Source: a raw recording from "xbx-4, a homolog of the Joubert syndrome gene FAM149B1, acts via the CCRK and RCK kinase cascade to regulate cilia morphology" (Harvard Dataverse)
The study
The authors study XBX-4, the worm homolog of the Joubert syndrome protein FAM149B1, in sensory cilia. The deposit holds GFP time-lapses of AWA, amphid and phasmid cilia in live wild-type worms and dyf-18 mutants (DYF-18 is the worm CCRK kinase), with kymographs and particle velocity measurements.

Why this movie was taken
It is one of many recordings collected to assess XBX-4 particle movement in cilia and compare genotypes. All recordings were deposited, including those filed as not moving or discarded, so movement should not be assumed here. This one shows the head of a live wild-type worm, imaged at the cilia of the AWA olfactory neuron. Grey is XBX-4::GFP from a gpa-4-derived AWA promoter (promoter and tag order inferred from the file name); dendrites and autofluorescence may also appear. One panel, single plane, 512 x 512 px, 0.133 µm per pixel; 274 frames, 0.262 s apart, 0 to 71.6 s. Each frame averages three raw frames. Contrast is fixed with gamma 0.5, bright spots may clip, and bleaching is uncorrected. The stack was probably motion-aligned, so shifting black edges and whole-image jumps or rotations can be artefacts. No stimulus is recorded; age, immobilisation and orientation are unknown.

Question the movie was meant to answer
Does XBX-4::GFP move in wild-type AWA cilia, and if so, where, in which direction and how fast?

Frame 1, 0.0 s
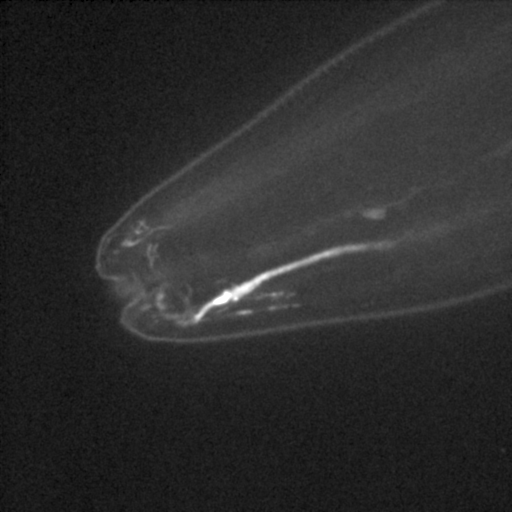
The AWA olfactory neuron is seen here in the head of a live worm, with XBX-4::GFP strongly enriched toward the anterior end of its dendrite. AWA's cell body lies farther back. Its dendrite runs to the nose and ends in a cilium which, from other work, has a single short trunk and then as many as 80 branches, spreading dorsally and ventrally into the neighbouring lips within the amphid sheath glia [PMC3965213]. It carries odorant receptors such as ODR-10, the diacetyl receptor.

Cilia make no protein of their own, so kinesin-2 motors haul IFT trains and cargo outward from the base and dynein-2 returns them. In other amphid cilia kinesin-II, active mainly at the base and transition zone, moves at about 0.5 µm/s [PMC7018031], and trains reach roughly 0.7 to 1.3 µm/s farther out. DYF-18/CCRK belongs to a kinase pathway regulating cilia and IFT. The recording tests whether XBX-4 travels in such trains, diffuses or stays anchored.

The tagged protein fills a long stretch of dendrite and peaks at a swelling, probably the dendritic ending and ciliary base. A thinner process continues about 4 µm toward the nose, probably the ciliary trunk, or stalk. Fine filaments nearer the mouth could be distal branches, though autofluorescence or cuticle may contribute, and the beaded streaks beside the dendrite are unassigned. A fainter second process may be the other AWA dendrite. This is a steady-state distribution: one frame shows accumulation, not transport.

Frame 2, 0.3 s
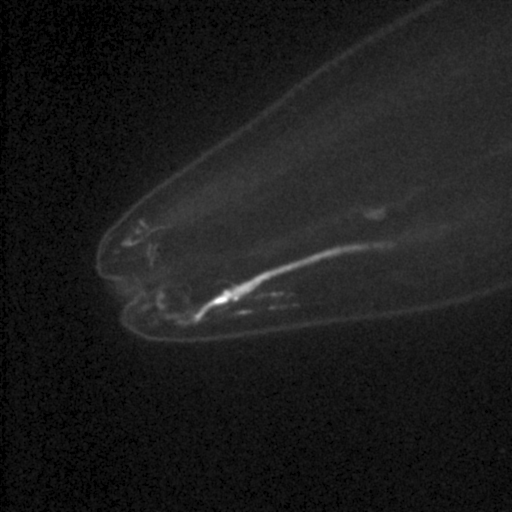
XBX-4 stays where it was in AWA: the dendrite, the peak near its ending and the thin process toward the nose keep their shape and position, and no discrete particle can be followed. This says little about transport, because at 0.7 to 1.3 µm/s an IFT train would advance only about 0.2 to 0.35 µm between these frames, close to the resolution limit, and would be hard to pick out against so much protein.

The dimming does not show protein leaving the cilium, since cuticle, tissue and the space outside the worm darken together, pointing to illumination or detection, perhaps with some bleaching.

With less saturation, the enrichment resolves into a compact peak roughly 2 µm long, just in front of a small side knob, with a broader, weaker stretch of dendrite behind. XBX-4 therefore probably concentrates at or near the ciliary base, perhaps retained there or queued for entry, although a locally thicker process could also raise the signal.

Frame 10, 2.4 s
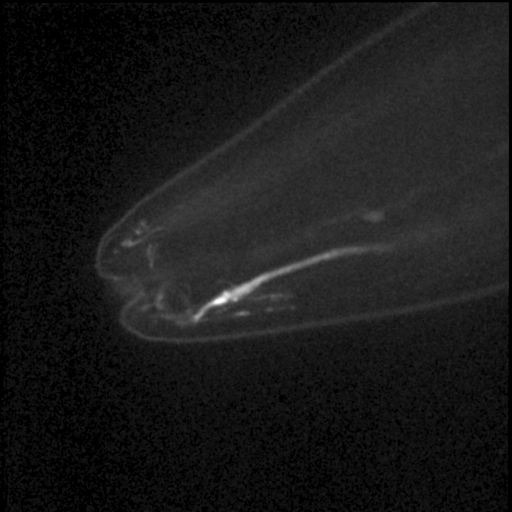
AWA keeps most of its XBX-4 in place over these two seconds: the peak at the probable ciliary base stays just in front of the side knob, and the process ahead of it stays filled. This interval is more informative than the last, because a train at typical IFT speeds would cover about 1.5 to 2.7 µm, a good part of that 5 µm process. No spot can be followed that far, so the bulk pool is not advancing as a block. A steady peak could still hide continuous exchange, with arrivals balancing departures, or a few faint moving particles.

The spot on the fainter second process also stays put relative to that process, which fits a local swelling or stationary pool better than a vesicle in fast dendritic transport. The streaks beside the dendrite and the fine filaments at the nose change slightly in sharpness and beading, without consistent direction. Slight tissue movement or a focus change is probably enough to explain that.

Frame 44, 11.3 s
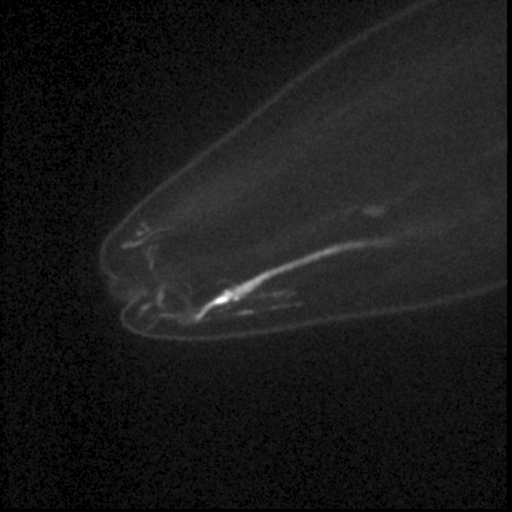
AWA holds its XBX-4 distribution steady over these nine seconds. The peak stays in front of the side knob and the process ahead remains filled. A train at typical IFT speed would cross that process in about 4 to 7 s, so the same pattern now persists for longer than one transit. This fits a retained basal pool, or one refilled as fast as it empties. It does not rule out transport, because a train could enter and leave between the sampled moments.

The dendrite and the swelling on the fainter process drift together by under 1 µm, first one way and then back past the start, while the lips change outline slightly. The tissue or its alignment is therefore shifting, rather than XBX-4 travelling along the dendrites. The signal drops at the same stretch of dendrite throughout, with a faint continuation behind. The dendrite probably leaves focus there, so the anterior enrichment I described at the start may be partly optical.

The nose filaments keep their arrangement but look more continuous, probably through focus.

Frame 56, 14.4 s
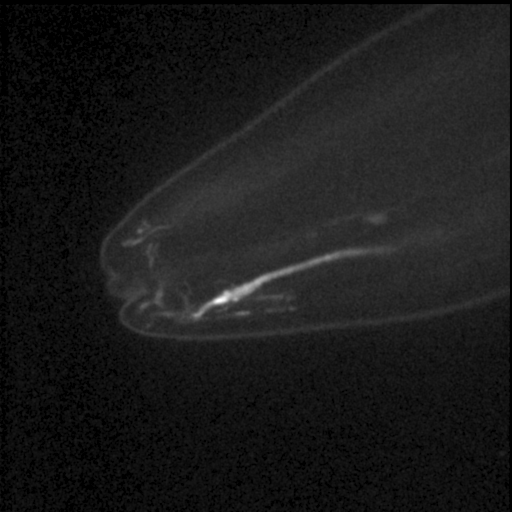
AWA keeps its bulk XBX-4 in the same places, but late in this interval a small pulse sets out along the stalk. From about 13 s a stretch some 6% brighter than its surroundings leaves the front of the basal peak and moves toward the nose, covering roughly 0.7 µm by 14.4 s, about 0.6 µm/s. That is near kinesin-II's speed in other amphid cilia, about 0.5 µm/s [PMC7018031], so it is probably an anterograde train, although one short run is weak evidence.

The head as a whole turns by about 2°. Behind the nose, the dendrite, the swelling on the fainter process and both body walls swing the same way by roughly 0.7 to 1.5 µm, mostly in the last second, while the lips move little. That shared pivot is not XBX-4 transport. It could be slight head movement or image alignment, and a black margin appearing along one edge makes alignment likely to contribute.

Relative to the tissue, the peak stays in front of the side knob and the process ahead remains filled, so most of the protein is retained or balanced by exchange. The fainter process looks slightly more continuous and beaded ahead of its swelling, probably through focus; no bead can be followed.

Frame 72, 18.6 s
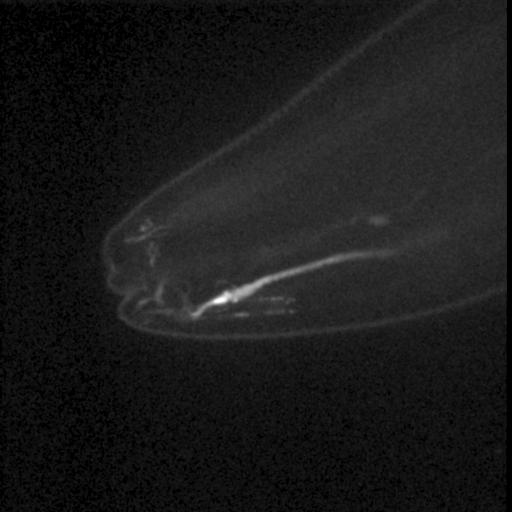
AWA sends an XBX-4 pulse outward along its stalk while the basal pool stays put. The brighter stretch that left the peak at about 13 s travels on toward the nose and nears the tip by about 17 s, having kept a speed of roughly 0.6 µm/s over about 2 µm. A second one starts from the front of the peak at about 18 s. Each adds only about 6% to the local signal, so the process still looks evenly filled at any one moment. The steady pace and nose-ward direction fit kinesin-2-driven trains better than diffusion, and better than focus, which changes a whole stretch at once.

The peak itself stays just in front of the side knob, so the pool feeding these pulses is retained or refilled as it empties.

The fainter neurite is now traceable for several micrometres behind its swelling as a thin thread angling away from the main dendrite. The thread comes and goes, so it is probably moving through focus; a neurite would not grow that far in seconds. It supports reading the swelling as a stationary varicosity along a continuous process, probably the other AWA dendrite, rather than a travelling vesicle.

The lips change outline and the nose filaments look thinner, probably through slight tissue movement or a focal shift rather than ciliary remodelling.

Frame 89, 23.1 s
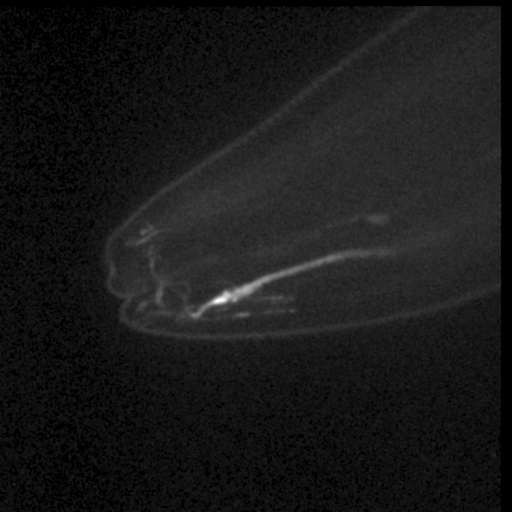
The distal filaments near the nose now look more like AWA's ciliary branches. A nearly continuous strand spans what had been separate pieces near the lips, and a faint arch runs back toward the tip of the bright process. If they truly join rather than merely overlap, XBX-4 extends into the distal arbor as well as the base. Cuticle or another autofluorescent structure remains possible.

The linkage appears mostly within the last second, too fast for ciliary growth over several micrometres. A focal shift is the likelier cause: the fainter neurite sharpens ahead of its swelling as the thread behind it fades, and wider black margins indicate that the head moved and was realigned.

Meanwhile the XBX-4 pulse that left the peak at about 18 s runs outward along the stalk and approaches its tip by about 22 s, again at roughly 0.6 µm/s. It is slightly slower than the 0.7 to 1.3 µm/s of trains in other amphid cilia and close to kinesin-II alone. The bulk stays concentrated in front of the side knob, so only a small share of the protein is seen moving.

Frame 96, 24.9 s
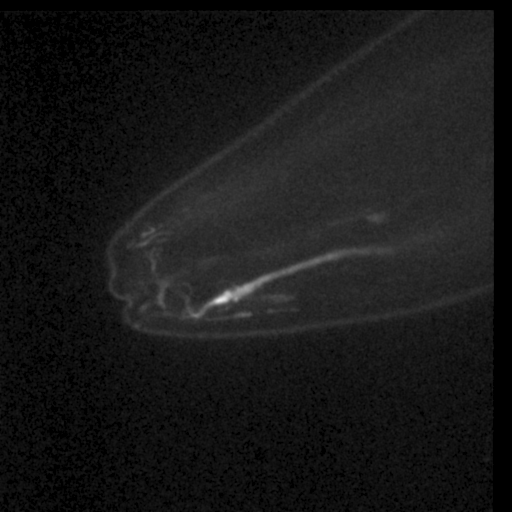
The link between AWA's bright process and the filaments near the nose is now more convincing. The process appears to turn sharply at its tip and continue as a thin, arched strand about 6 to 7 µm long, meeting the filament behind the lips. This strengthens the reading that XBX-4 occupies a branched distal cilium as well as the base, although a single plane cannot exclude crossing structures.

The arch was already faintly present and sharpens along its length without an advancing tip, so it is probably coming into focus rather than growing or filling by transport. The stalk dims at the same time, which also fits a tilt. The lower streak beside the dendrite becomes more continuous toward the process tip while its upper neighbour blurs. It could be a backward-running branch, but its identity remains open.

The peak stays in front of the side knob, and no XBX-4 pulse can be followed while the stalk is out of focus. The arch is unlikely to show trains either: in other wild-type AWA cilia, IFT protein OSM-6 moves in the primary stalk and only very rarely in the thin branches [PMC11593760].

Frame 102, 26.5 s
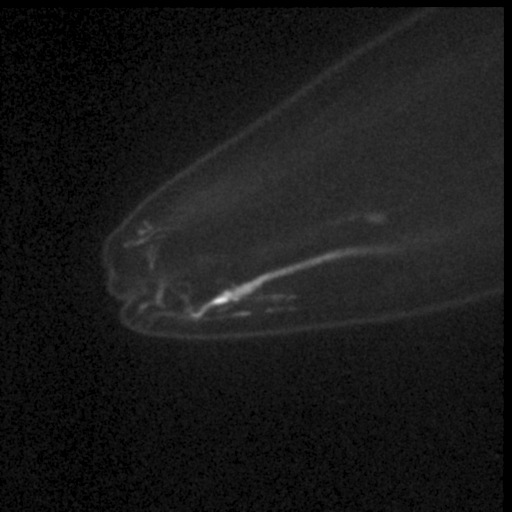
AWA's distal strands drop back out of focus, while the XBX-4 pool at the probable ciliary base stays just in front of the side knob. The arch from the process tip stays traceable for most of the interval, then blurs in the final few tenths of a second, and the filament behind the lips separates into pieces again. Clearing 6 to 7 µm by typical IFT would take roughly 5 to 9 s, so retrograde transport or branch retraction is a poor explanation.

The lips bulge forward by about 0.5 µm and the lower lip rounds out, while the dendrite and the fainter neurite's swelling barely move, so the nose tissue probably deformed or tilted through the focal plane. Beside the dendrite, the upper streak sharpens as the lower one breaks up, reversing the earlier change, which also fits refocusing.

A typical train would advance 1.1 to 2.1 µm, yet no particle can be followed. The arch's brief visibility limits its use for detecting trains.

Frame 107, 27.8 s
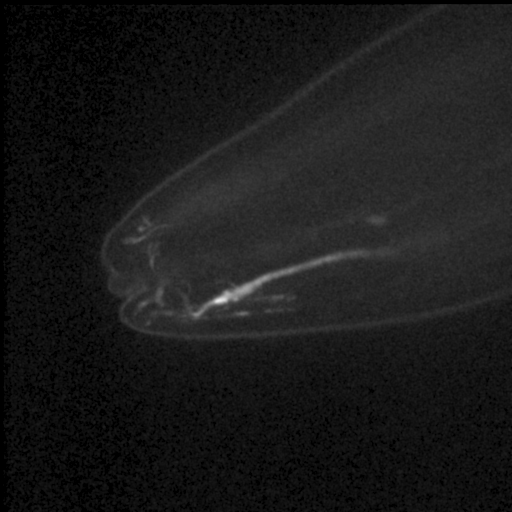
AWA's XBX-4 pool again stays put, with its peak just in front of the side knob and the process ahead still filled. A typical IFT train would advance about 0.9 to 1.7 µm in this time, but no spot can be followed along that process, so retention or balanced exchange remains the simplest account, with faint trains possibly hidden.

The nose tissue keeps changing shape: the small lip beside the mouth rounds into a distinct bulge. Farther back, the body wall, dendrite and swelling shift together by less than 1 µm as the black margins change, which points to slight head movement plus realignment rather than transport.

Part of the strand near the process tip resharpens as a short loop, supporting the focal explanation for its earlier fading. A small spot appears in the lower lip only at the end. With no visible path leading to it, it is more likely a structure entering focus than a delivered particle.

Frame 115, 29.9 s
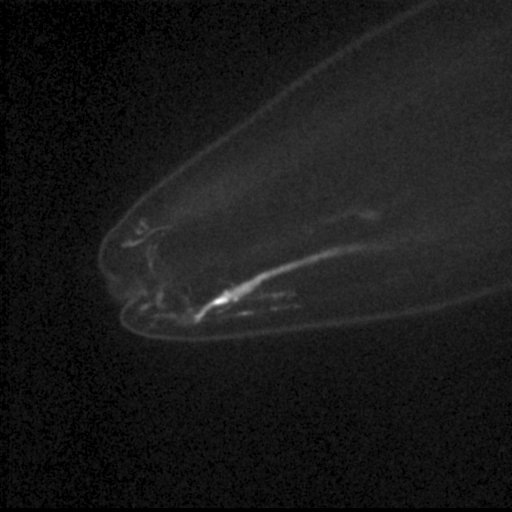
AWA's XBX-4 pool remains in place while the head pivots around it. Behind the peak, the dendrite, the fainter neurite's swelling and the body wall swing the same way by about 0.7 to 1.1 µm, while the process tip shifts slightly the opposite way. That is rigid rotation of less than 2°, from head movement or realignment, not transport. The peak keeps its place just in front of the side knob. A typical IFT train would cover about 1.5 to 2.7 µm, up to half of the process ahead, but none can be followed, so retention or balanced exchange still fits and faint trains may be hidden.

The fainter neurite becomes clearer ahead of its swelling, joining it as one gently bent strand. This strengthens the reading of a varicosity on a continuous process. No bead advances along it, so refocusing is likelier than filling.

The small lower-lip spot fades and the rounded lip bulge flattens, so that spot probably passed through focus rather than being delivered.

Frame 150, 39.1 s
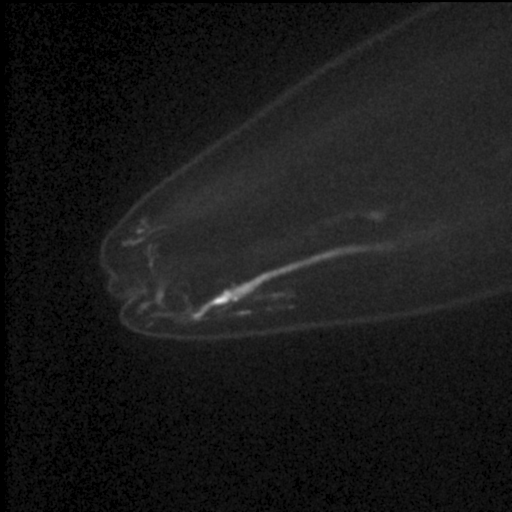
AWA again holds its XBX-4 pool at the probable ciliary base, now over 9 s, long enough for an IFT train at typical speed to travel 6 to 12 µm, more than the length of the process ahead. The peak stays just in front of the side knob and that process remains filled without a lasting gap. Outward pulses are hard to trace while the process is dim. One possible run leaves the peak at about 37 s and advances only some 1 µm, at about 0.5 µm/s, so traffic probably continues but is mostly lost against the bulk signal.

Farther back, the bright dendrite becomes visible over about 2 to 3 µm more, mainly late in the interval, with a faint continuation behind. No front advances from the cell body, so this stretch probably came into focus; the earlier drop-off was therefore at least partly optical. The fainter neurite's swelling shifts by less than 1 µm as the body wall moves and the lips change outline, consistent with head movement or realignment.

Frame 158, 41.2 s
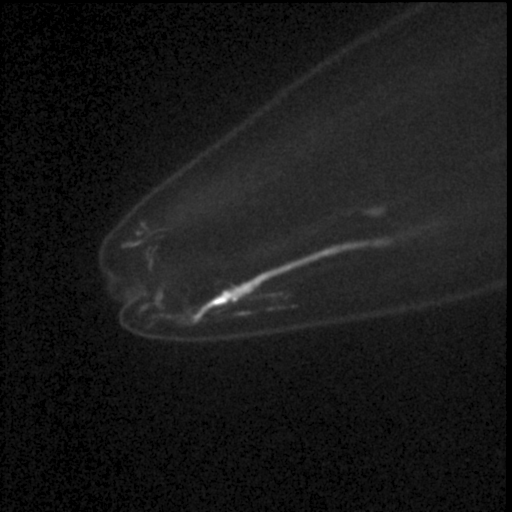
AWA keeps its XBX-4 pool at the probable ciliary base while the head pivots slightly around it. The dendrite behind the peak and the fainter neurite's swelling shift together by about 0.6 µm and the body wall farther back by about 1 µm, while the process tip moves slightly the opposite way. That is a rotation of 1 to 2°, from head movement or realignment, not transport.

The peak stays in front of the side knob. The process ahead looks more evenly filled up to its tip, but no spot advances along it, though a typical IFT train would cover about 1.5 to 2.7 µm. Refocusing is therefore likelier than a wave of arriving protein, and retention or balanced exchange still fits.

The short loop at the process tip fades while the lower streak beside the dendrite becomes more continuous and its upper neighbour blurs. The fainter neurite also dims ahead of its swelling, which stays distinct. These opposing changes fit a small tilt through the focal plane better than branch remodelling.

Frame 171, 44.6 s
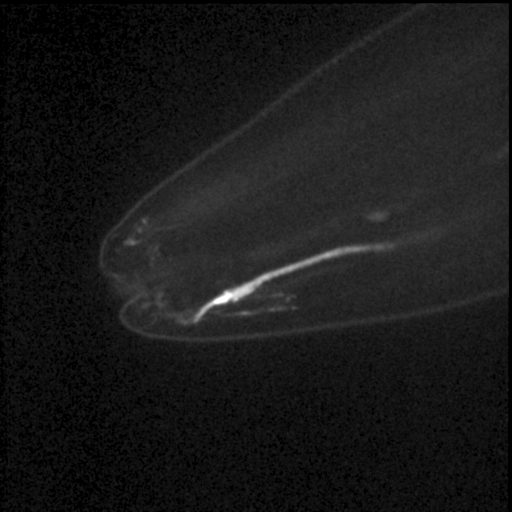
AWA comes into sharper focus in this interval, and XBX-4 can again be seen leaving the base. At about 43 s the dendrite roughly doubles in brightness within half a second and the stalk brightens with it, with no front advancing from either end. New protein could not fill more than 10 µm that fast, so the neuron has moved into the focal plane.

Along the stalk, a brighter stretch sets out from the front of the peak at about 41.5 s, before that change, and continues through it toward the nose at roughly 0.5 µm/s, covering about 1.4 µm by 44.6 s. Its pace fits a kinesin-II-driven train. The peak remains just in front of the side knob.

Behind the peak, the dendrite and the fainter neurite's swelling move together toward the nearer body wall by about 0.3 to 0.6 µm, and that wall shifts by about 0.8 µm, consistent with head movement or realignment.

The nose filaments fade and break into spots as the forward hook at the process tip and the lower streak sharpen, while the fainter neurite ahead of its swelling disappears. A faint strand also emerges alongside the dendrite without an advancing end. These too point to a focal shift. That strand could be another neurite or branch, but its identity is open.

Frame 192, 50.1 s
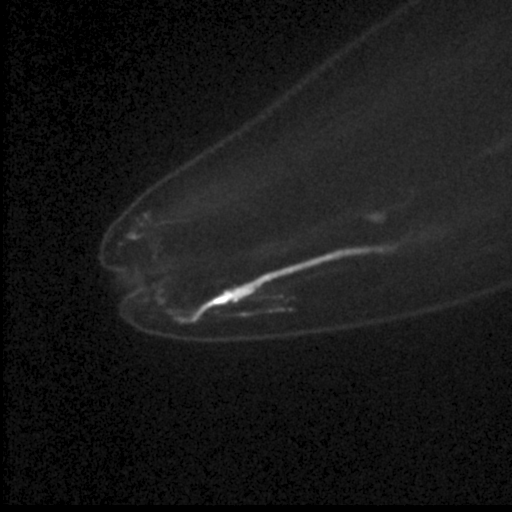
AWA moves XBX-4 outward along its stalk while most of the pool stays at the probable ciliary base. The pulse that left the peak at about 41.5 s reaches the far end of the process by about 47 s, at roughly 0.5 µm/s, and another leaves at about 49 s. With the stalk in good focus, brightness fluctuations run consistently from base to tip; none can be followed reliably the other way. That fits anterograde trains, with dynein-2 return traffic either too faint or too dispersed to see. The peak stays just in front of the side knob.

The notch between the lips deepens and the spots near the mouth shift by nearly 1 µm, while the dendrite and the fainter neurite's swelling barely move. Farther back, the body wall bends slightly. This is local deformation rather than rigid rotation, with realignment perhaps contributing.

That tilt probably sharpens the forward hook, a strand continuing from the process tip toward the lips. The arch seen earlier is now gone, so these are probably two branches leaving the tip at different depths. Behind the swelling, a thread comes and goes, roughly in line with a streak farther back; the two may belong to one neurite.

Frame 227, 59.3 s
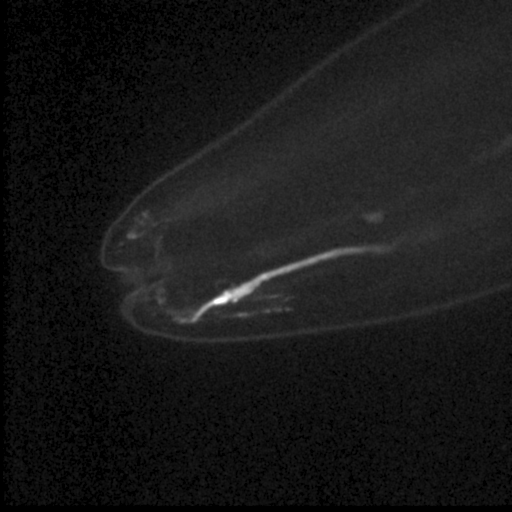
AWA runs its clearest XBX-4 traffic of the recording so far: several pulses follow one another along the stalk from the front of the peak toward the nose. One that left at about 49 s nears the tip by 53 to 54 s, another runs from about 52.5 to 56 s, and a fainter one from about 55 to 59 s. They advance at roughly 0.5 to 0.9 µm/s, and all the motion in this focused period pooled gives about 0.6 µm/s. Each is only 3 to 6% above the local signal. This fits kinesin-2 carrying XBX-4 in or with IFT trains, although no IFT marker is present to show it. No matching inward traffic stands out.

The peak stays just in front of the side knob, so departures are balanced by resupply or involve a small fraction of the pool.

A faint curled strand, roughly 2 to 3 µm across, also becomes recognizable beside the base on the side opposite the two streaks, with no advancing tip. It probably came into focus rather than grew. It could be another ciliary branch or a fold of membrane near the base, but its attachment is unresolved.

Meanwhile, the thread behind the fainter neurite's swelling fades as the streak farther back strengthens, and the lips shift by less than 0.5 µm, all consistent with a slight focal tilt.

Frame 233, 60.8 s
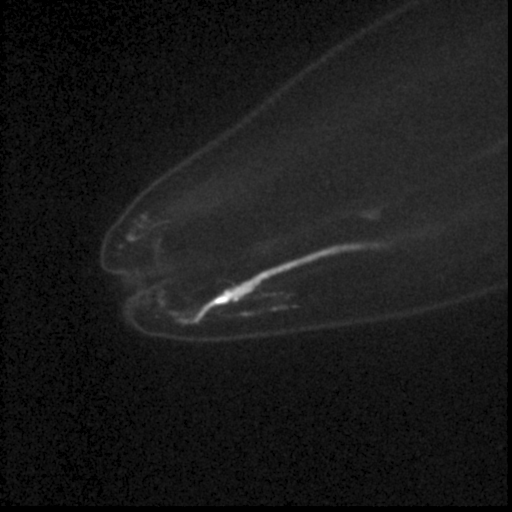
AWA's XBX-4 pool at the probable ciliary base stays put while the head behind it swings slightly and slips in focus. The peak remains just in front of the side knob and the process ahead stays filled. A train at the 0.6 µm/s pace seen earlier would advance only about 1 µm in this time, and none can be singled out.

At about 60.5 s the dendrite dims by some 15% almost at once along its length. That is too abrupt for protein to leave, so the neuron has drifted partly out of the focal plane.

The dendrite's rear end and the fainter neurite's swelling move together by about 0.4 µm, mostly sideways and away from the nearer body wall, while the process tip moves slightly the other way. Motion across the dendrite rather than along it indicates a small pivot, with realignment contributing, not shortening or transport.

The swelling now tapers into a faint strand ahead of it, again supporting a varicosity on a continuous neurite. A thin arch near the upper lip also sharpens while the upper streak beside the dendrite blurs, which fits refocusing. The curled strand beside the base persists, so it is probably a real structure, though its attachment remains unclear.

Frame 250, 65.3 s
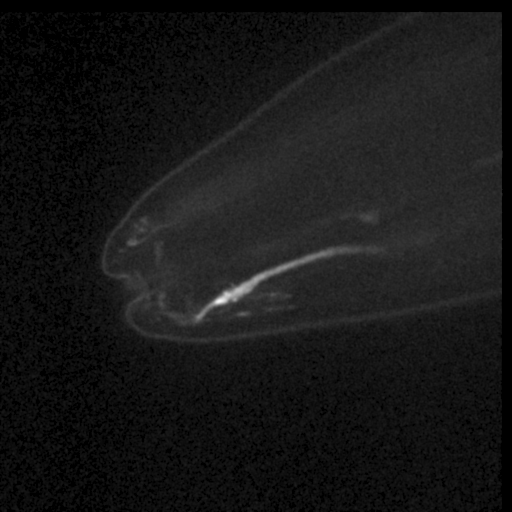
AWA's XBX-4 pool stays at the probable ciliary base while the neuron tilts further out of focus. The peak remains just in front of the side knob, but the stalk and the forward hook at its tip each lose nearly half their signal, the peak dims, and the curled strand and lower streak fade too. The dendrite drops again in a quick step near 65 s. Loss in dendrite, stalk and branch together is tilt or defocus, not XBX-4 passing from base to branch. A fine strand farther toward the lips stays visible, so that part probably lies at another depth.

The stalk is too dim late in this interval to follow transport. A brighter patch seems to move outward from about 63 s, but it coincides with the fading and cannot be counted as a train.

The dendrite's rear end and the fainter neurite's swelling shift the same way by about 0.2 to 0.4 µm, and the body wall farther back somewhat more, mostly in the last second. Such movement behind a fixed base indicates a small pivot or bend, with realignment contributing, not transport. The bead left in the lower streak was already there, so it is not a moving particle.

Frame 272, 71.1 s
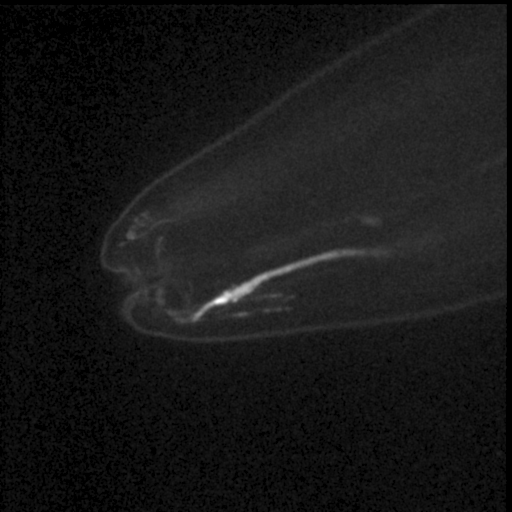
AWA holds its XBX-4 pool at the probable ciliary base to nearly the end of the recording. The peak stays just in front of the side knob and the process ahead remains filled over 5.8 s. A train at the earlier 0.6 µm/s pace would cover about 3.5 µm, nearly the whole process, but the stalk is now dim and out of focus and no pulse can be followed.

The lips and nearby spots shift forward by about 0.5 to 1 µm, while the fainter neurite's swelling and the body wall behind swing the other way by a similar amount. This is slight head movement or realignment. The lower streak regains continuity and the curled strand and upper-lip arch sharpen without an advancing tip, so these structures probably came back into focus rather than filling with XBX-4.

Across the recording, AWA keeps most XBX-4 at the base, probably extends some into distal branches, and sends small pulses outward along the stalk at about 0.6 µm/s whenever that stalk is sharp enough to judge. Inward movement was not resolved, and how much of the basal pool exchanges would need photobleaching.

